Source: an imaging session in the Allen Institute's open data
# A brief drink quiets some motor cortex cells and sets others firing in turn

A mouse was given twenty minutes to earn water by activating one neuron in its motor cortex. The neuron did not improve. When its activity could bring water, it burst about three times a minute, as it had at rest, and roughly half the trials failed.

Its neighbours, however, responded strongly to each success. Eight cells that were busy through the dry spells fell almost silent, and stayed quiet for seconds after the tongue had stopped. Meanwhile came a procession of seven other cells, marking the arrival of the spout, the drink, the last lick and the pause that followed. The next trial therefore often began in a circuit still unsettled by the previous success. Even the chosen neuron seemed drawn into this aftermath, sometimes firing long trains that held up the next trial.

These observations come from 22 hand-picked cells in one session in one mouse. The mechanisms offered for them are conjectures.

## The circuit and the task

Layer 2/3 of primary motor cortex combines sensory, frontal and thalamic input and passes the result to the deeper cells that project to the brainstem and spinal cord. Its excitatory neurons excite one another and share local inhibitory neurons, so they can both cooperate and compete. The cells here lay 125 µm deep, near the top of that layer, in a female almost a year old. Her excitatory neurons made the calcium indicator GCaMP6s, which brightens with spiking and fades over a second or more. They were imaged about 19 times a second, through nearly four minutes of rest and then 76 complete trials.

Each trial began with a water spout, the port, withdrawing out of reach, followed by a tone. Whenever one cell, the conditioned neuron, was brighter than a threshold, the port stepped closer. The steps followed this cell within about a tenth of a second, and followed no other cell closely. If the port advanced 6 mm within ten seconds, a lick released water. The port then stayed in place until the next trial, which could not start until the conditioned neuron had quietened.

Other work shows that mice can learn this within minutes. Across ten animals, the conditioned neuron's activity roughly doubled in 40 trials while most surrounding cells changed little (Daie et al., 2026, bioRxiv preprint). How much practice this mouse had already had is not recorded.

Below, activity is given in standard deviations (SD) of each cell's own signal during the task. An event, or burst, is a rise of at least 1.2 SD within half a second and probably reflects several spikes. The first trial, spoiled by an optical artefact, counts only towards the success rate.

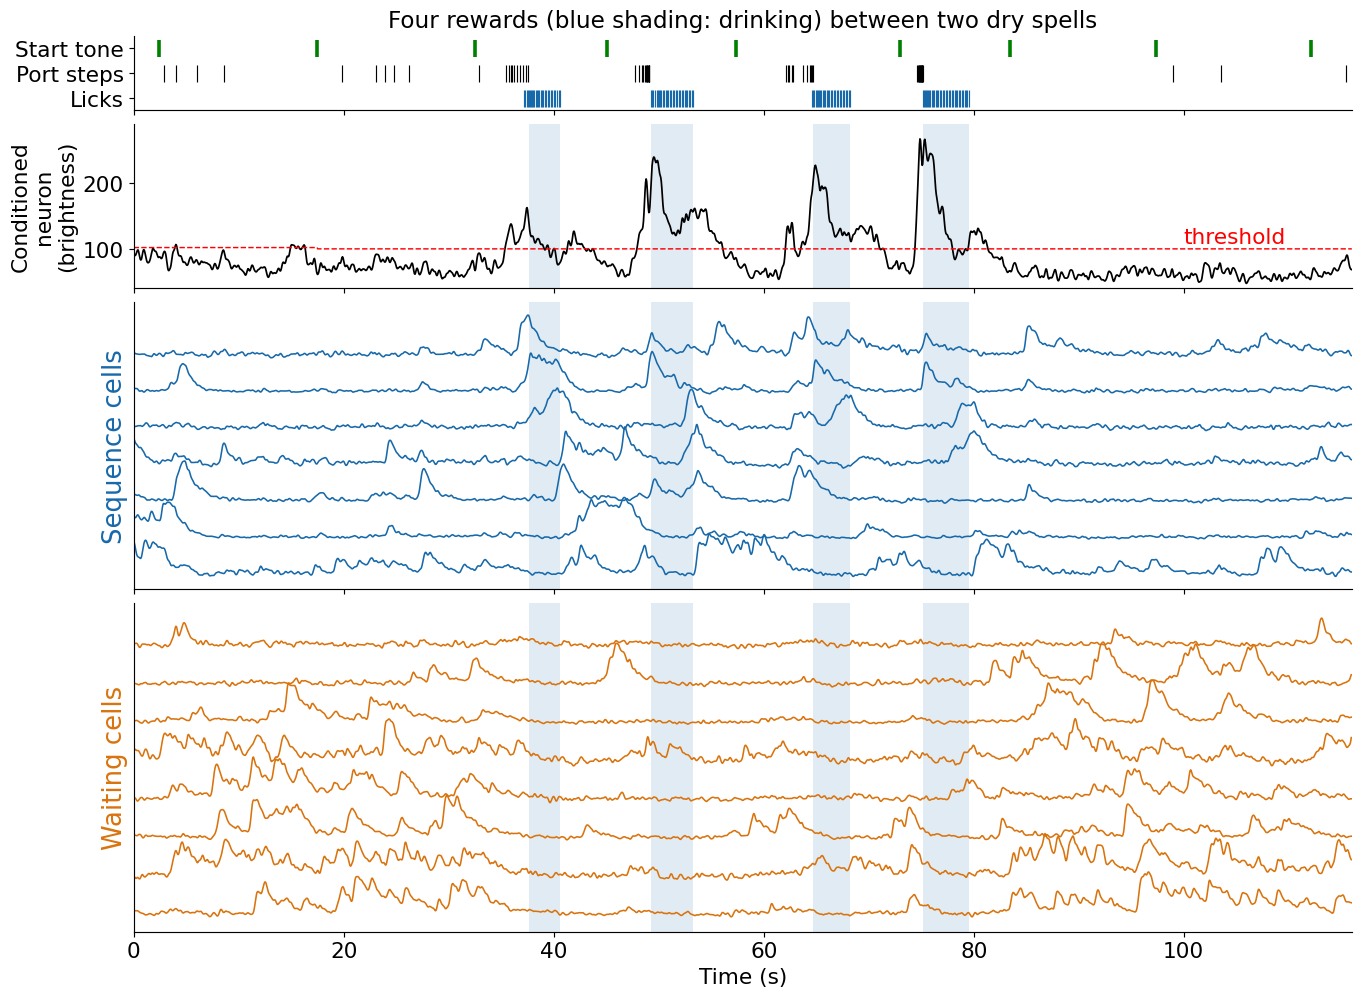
In this two-minute excerpt, the cells drawn in orange are active while trials fail. Four bursts from the conditioned neuron then bring four drinks, the orange cells subside, and the blue cells take turns. When the rewards stop, the orange cells return.

## 1. Drinking quiets most cells, and eight stay quiet afterwards

The mouse drank in a stereotyped way. She licked about nine times a second at first, slowed to seven, and stopped a median of 3.5 s after the reward (range 2.4 to 4.4 s). The port remained within reach for at least another 3.3 s, so stopping was her own doing.

In the later part of the drink, 15 of the 22 cells were reliably below their average activity and only three were above it. Eight of the 15 had shown no excitation as the port arrived and were still suppressed two to four seconds after the last lick. I call them waiting cells, after the periods in which they were most active.

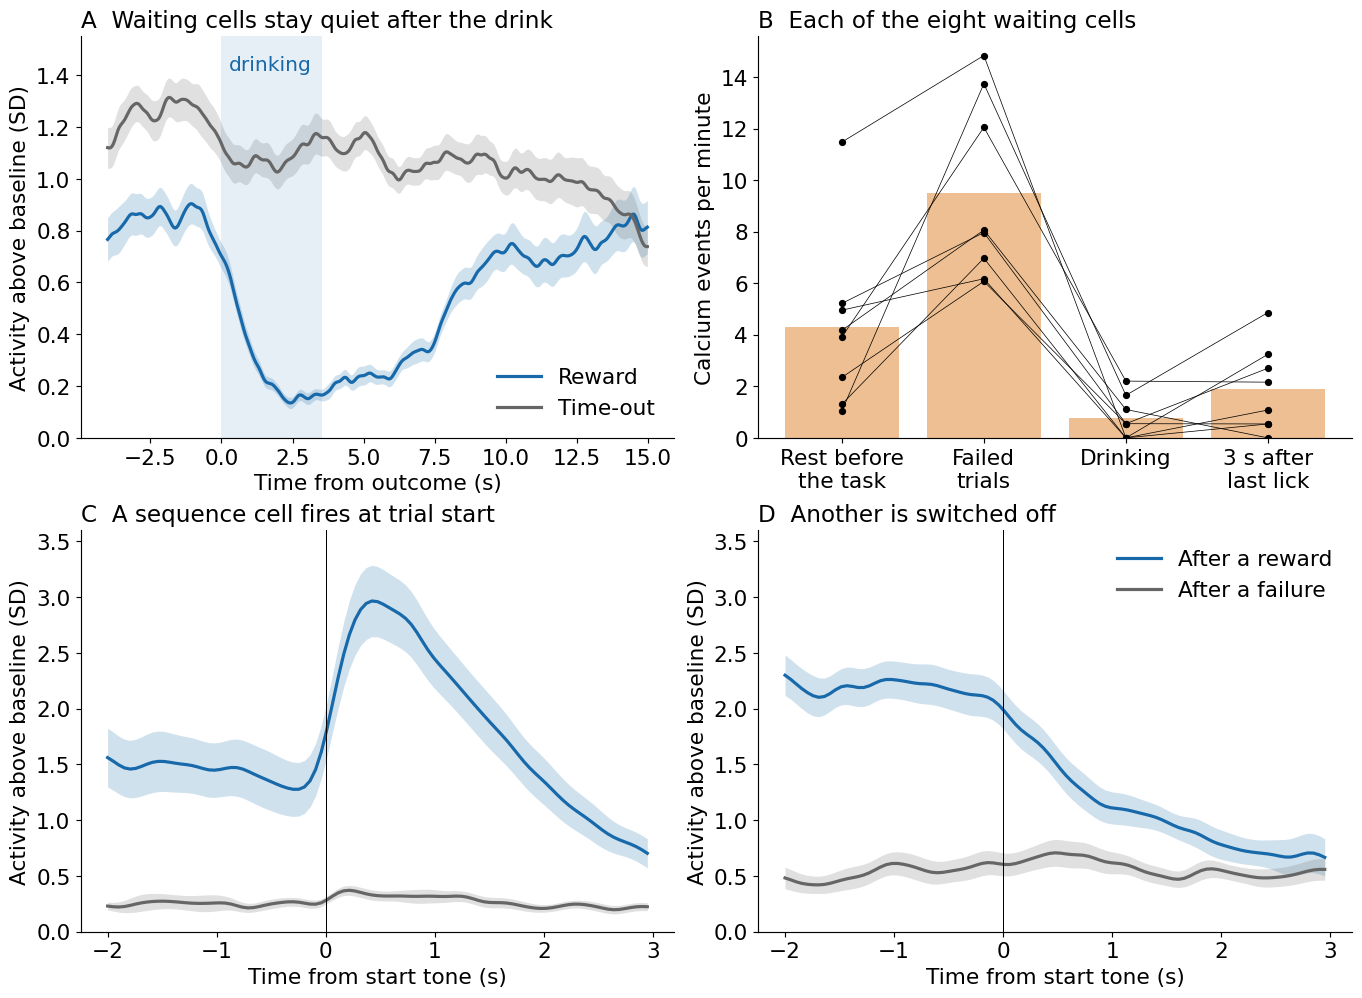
Waiting cells produced 9.5 events per minute each during failed trials, 0.8 during drinking and 1.9 in the three seconds after the last lick (panels A and B). Drinking thus removed about nine tenths of their events. Cells picked for their suppression on half of the rewards fell from 10.0 to 1.1 events per minute on the other half. A time-out did not silence them; they continued at 9.6 per minute.

Recovery was slow. If no further reward came, the group was halfway back about 9 s after the reward and fully back by about 14 s (panel A also includes cases where one did). The sluggish indicator cannot explain this, since it prolongs activity and cannot prolong silence. Part of the recovery seems to be triggered by the next trial, which withdrew the port a median of 8.2 s after reward. About ten seconds after a reward, the group stood at 0.94 SD above baseline if a new trial was under way and 0.51 SD if it was not (13 and 10 cases, the latter held up by the conditioned neuron). The lingering quiet may therefore owe as much to a spout still at the mouth as to the drink.

Monkey motor and premotor cortex contain cells that fire more after unrewarded reaches than after rewarded ones (Ramkumar et al., 2016, PLoS One). A comparison of outcomes would give the waiting cells the same label, but here the difference arises because reward interrupts ongoing activity. Failure adds nothing. My guess is that these cells are driven by a posture or state of readiness that the mouse gives up to drink and resumes gradually. Their input could be withdrawn, or local inhibition could rise. Calcium signals cannot tell these apart.

## 2. Seven cells take turns from the port's arrival to the pause after drinking

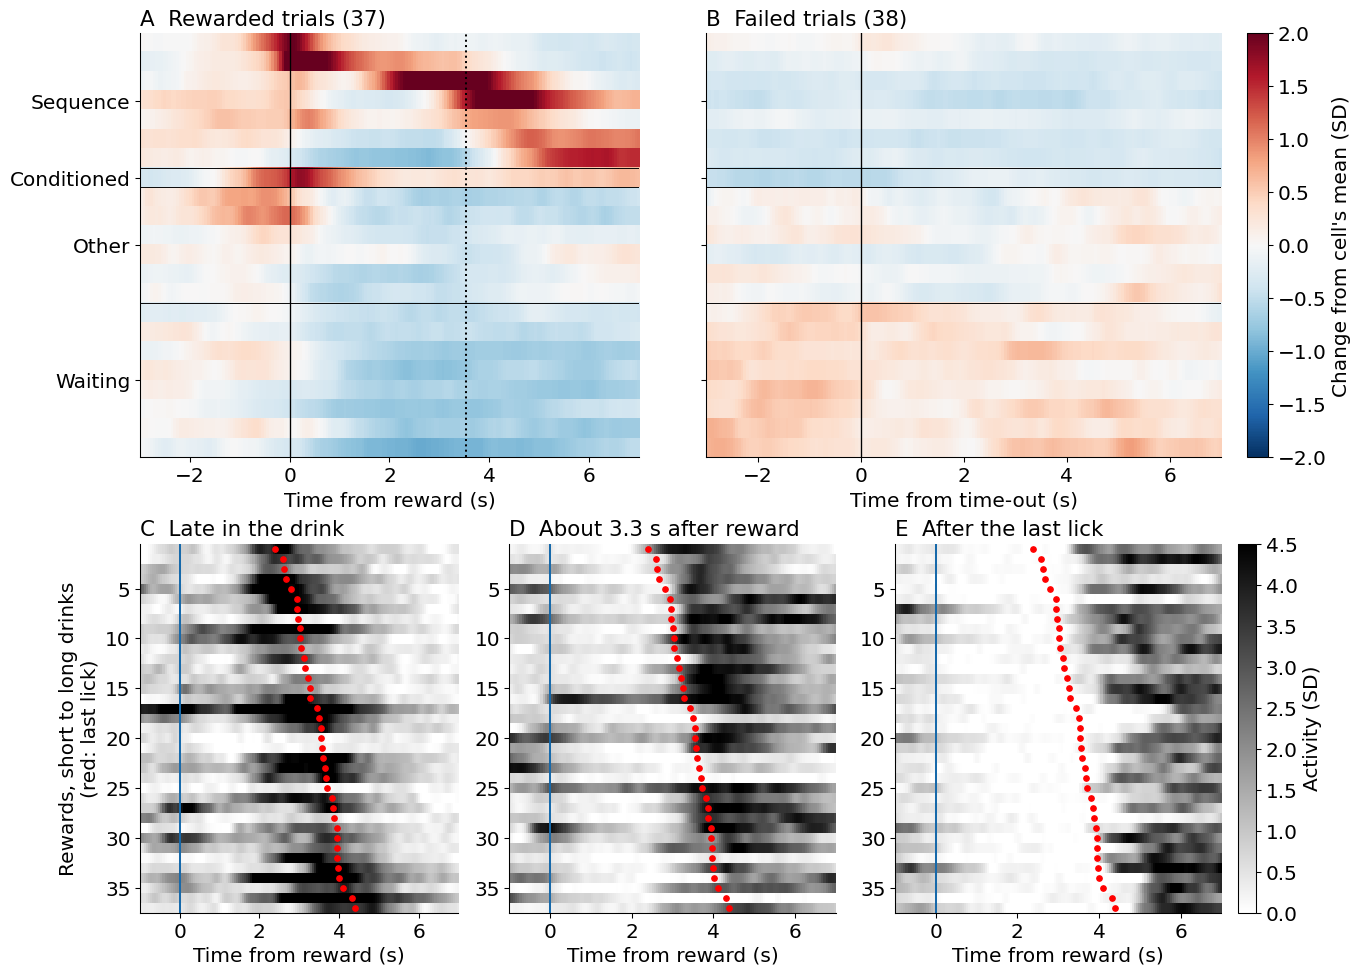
Against this quiet background, seven cells became active in succession (panel A, where the dotted line is the typical last lick). The first rose 0.45 s before the reward, as the port came in. The second rose 0.2 s before it, at about the first tongue contact. A third began 2.0 s after the reward, in the middle of the drink. Two more began at 3.3 s, around the last lick; one of these also fired at the start of drinking. The last two began at 4.2 and 4.5 s, after contact with the spout had ended. These are median times to half of each response's height.

Six of the seven responded on 27 to 36 of the 37 rewards. The cell with two peaks gave its late response on only 17. The other six peaked in the same order on odd and even rewards. The pattern across all 22 cells was distinctive enough to give the time since reward, within the first seven seconds of a held-out trial, with a median error of 0.5 s. Chance was 2.0 s. Nothing comparable followed a time-out (panel B).

The simplest mechanism is that consumption has stages, such as reaching with the tongue, lapping, swallowing and resettling the jaw or paws, and that each stage supplies different motor or sensory input. The cells need not excite one another in a chain. Indeed, later cells often fired on trials when an earlier one had stayed silent.

## 3. Some late cells follow the tongue, and one keeps closer to the clock

Because drinks varied in length by two seconds, they separate cells timed from the reward from cells timed by the end of licking (panels C to E above).

The last cell in the sequence followed the tongue (panel E). It produced no events during any drink, then switched on after 36 of the 37, a median of 1.1 s after the last lick. For each extra second of licking, its onset came 0.87 s later (95% interval 0.45 to 1.24). It then typically stayed active for seconds. The cell with two peaks also tracked the last lick, rising 0.14 s after it and shifting by 1.1 s per second (0.8 to 1.5). The second-last cell was too variable to assign.

Another cell looked, on average, like a perfect signal of stopping, since its median onset coincided with the last lick (panel D). Yet it shifted only 0.28 s per extra second of licking (0 to 0.46). Half of its onsets fell between 3.0 and 3.5 s after the reward, so it tended to fire after short drinks had ended and before long ones had. The mid-drink cell was intermediate (panel C). It shifted 0.48 s per second and led the last lick by about 1.2 s.

Cells that fire at nearly the same moment can therefore be tied to different things. Those that follow the tongue may be released from inhibition when licking stops, or driven by whatever the mouse does next. The more clock-like cell might follow the time needed to clear a drop of fixed size, or a blue-light command issued 2.3 s after every reward (see below). Cerebellar Purkinje cells are known to ramp up before licking bouts end (Gaffield, Sauerbrei and Christie, 2022, eLife), which makes input from the cerebellum through the thalamus one candidate for the mid-drink cell's lead. Nothing here shows that these cortical cells stop the tongue.

## 4. The start of a trial has a different effect after a reward

Seven of the 22 cells responded differently to the start of a trial depending on how the previous one had ended. The clearest was the second-last cell of the sequence (panel C of the figure on waiting cells). After a reward it jumped by 1.35 SD, on top of already raised activity. After a failure it moved by 0.09 SD. It gave a response larger than 1 SD on 22 of 36 starts that followed reward, and on 1 of 39 that followed failure. At the same moment the last cell of the sequence shut down, falling by 0.76 SD within a second (panel D).

This resembles a memory of the outcome, but there is a plainer rival. After a reward the port withdraws from beside the mouth, whereas after a failure it withdraws from farther away. The second-last cell was already rising as the tone sounded, about 0.2 s after the port began to move, which points to the port as the trigger. That cell did not respond when the port withdrew from halfway in or closer after 11 failures (0.12 SD). Two cells outside the sequence did respond on those occasions, by about 1 SD. They were also active as the port approached, so they may report its movement or the mouse's reaction to it.

Either the sequence cell detects the loss of something close to the face, or the state that follows drinking makes it responsive. In both cases, the circuit enters a trial from one of two quite different starting points.

Successes did come in runs: 64% of trials succeeded after a reward and 36% after a failure. But among trials with the same preceding outcome, the waiting cells' activity before the tone predicted the next result at about chance. Slow changes in motivation or in the signal's brightness could also produce runs.

## 5. The conditioned neuron did not improve, and often fired between trials

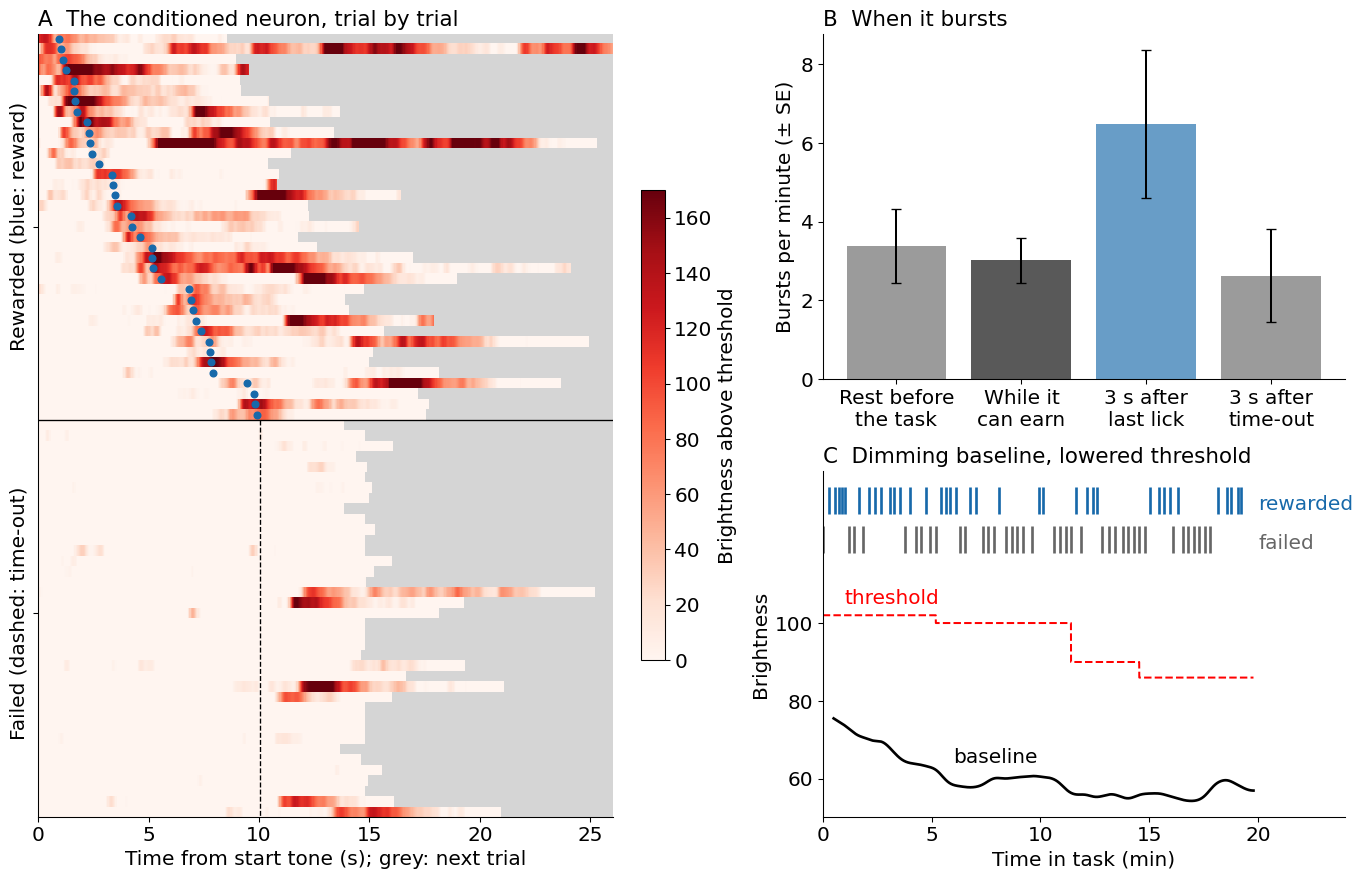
The mouse won 37 of 76 trials: 13, 8, 6 and 10 in successive blocks of 19. Successes took a median of 4.2 s and were abrupt, with about nine tenths of the port's steps coming in the last two seconds. A clear burst accompanied 28 of the 37. The rest were won by smaller rises, to which surrounding tissue may have contributed. In failed trials the cell was nearly silent (panel A).

While it could move the port, the neuron burst 3.0 times per minute, compared with 3.4 at rest before the task (panel B). Across the four quarters of the session the rate was 4.7, 2.7, 2.4 and 2.9. The counts are small, so a modest change could be hidden, but there is no sign of the growth seen in other mice. The tone alone did not rouse the cell. It burst within two seconds on 9 of the 36 starts that followed a reward, winning all nine, but on only 1 of the 39 that followed a failure.

In the three seconds after the last lick, the rate was 6.5 per minute, about twice that in the earning period. This rests on 12 bursts and is only suggestive (p = 0.03, or 0.16 if closely spaced bursts count once). About half of the cell's above-threshold signal came after licking had finished. Its activity between trials delayed the next start by 156 s in total, 13% of the session, and once by almost 24 s. Three quarters of that delay followed rewards.

The task also became harder for a reason the mouse could not control (panel C). The cell's baseline dimmed by about a quarter, more than the roughly 15% typical of its neighbours, probably through bleaching or drift of the tissue. The gap between baseline and threshold widened from about 28 to 41 brightness units before reductions in the threshold restored it. This may explain some of the mid-session slump, although the link between the gap and success was not reliable (p = 0.13).

One guess is that some of this cell's input belongs to the state that follows drinking, which would both delay the next trial and help to win it. Late firing need not explain the failure to learn, since it also lengthened the pauses in mice that did learn (Daie et al., 2026).

## 6. The opposition between the groups is weaker without reward

Sequence cells and waiting cells were anticorrelated across the task (r = −0.40), as their opposite responses to reward require. The correlation was only −0.09 more than 15 s after a reward, and +0.04 at rest. But background fluorescence shared by all cells can mask opposition, and subtracting an estimate of it gave about −0.3 and −0.2.

A partial switch also occurred without water. On 28 occasions in dry spells the brain shifted by more than 1.3 µm, presumably because the mouse moved. Around these moments, waiting cells fell from 9.4 to 5.5 events per minute and sequence cells rose from 2.4 to 5.9, possibly inflated by the shift itself. The first five sequence cells carried the rise, roughly together. They may follow movements that drinking merely calls up in a reliable order.

Both groups were quieter at rest. Sequence cells averaged 0.9 events per minute, against 4.4 in the task, which makes rest a weak test of rivalry. Waiting cells averaged 4.3, less than half their rate in failed trials, and all eight were lower; one went from 1.0 at rest to 13.7. Waiting for water thus seems an active condition for them.

Some structure did carry over. The average pair of cells was barely correlated at rest (r = 0.05), but the pattern of which pairs went together resembled the pattern in the task's dry spells (similarity 0.45, or about 0.25 counting only clear transients). It bore little resemblance to the pattern in the 15 s after reward (0.13). In a handful of episodes at rest, the mid-drink and clock-like cells fired together, about 0.1 s apart (r = 0.68). After rewards, one led the other by 1.3 s.

One reading is that cells have lasting partnerships, set by shared input or local connections, and that consuming a reward temporarily imposes a different order on them.

## What else could produce these patterns

The brain shifted sideways by about 2 µm at the moment of reward, so the earliest responses in the sequence may include some motion artefact. The shift was about 0.6 µm over the following seconds. At moments when the brain was nearly still, the late responses remained and the waiting cells' suppression was unchanged. Background fluorescence is also an unlikely cause: the waiting cells dimmed about four to ten times more than the signal common to all cells, while other cells brightened.

The protocol also issued a command for a blue-light pulse, one to six seconds long, after each trial. The records do not establish whether light reached the brain after the first trial, or whether the cells could respond to it. Fluorescence dipped by only 2 to 3% during these commands. The same command followed failures without producing the sequence or the silence, and the silence began two seconds before it. An interaction between light and reward cannot be excluded, particularly for the clock-like cell.

The largest unknown is the rest of the body. No pupil, whisker or limb measurements were available, so the long aftermath of reward could reflect movement, arousal, the nearby spout or the value of the water. Whichever it is, it often lasted into the next trial.

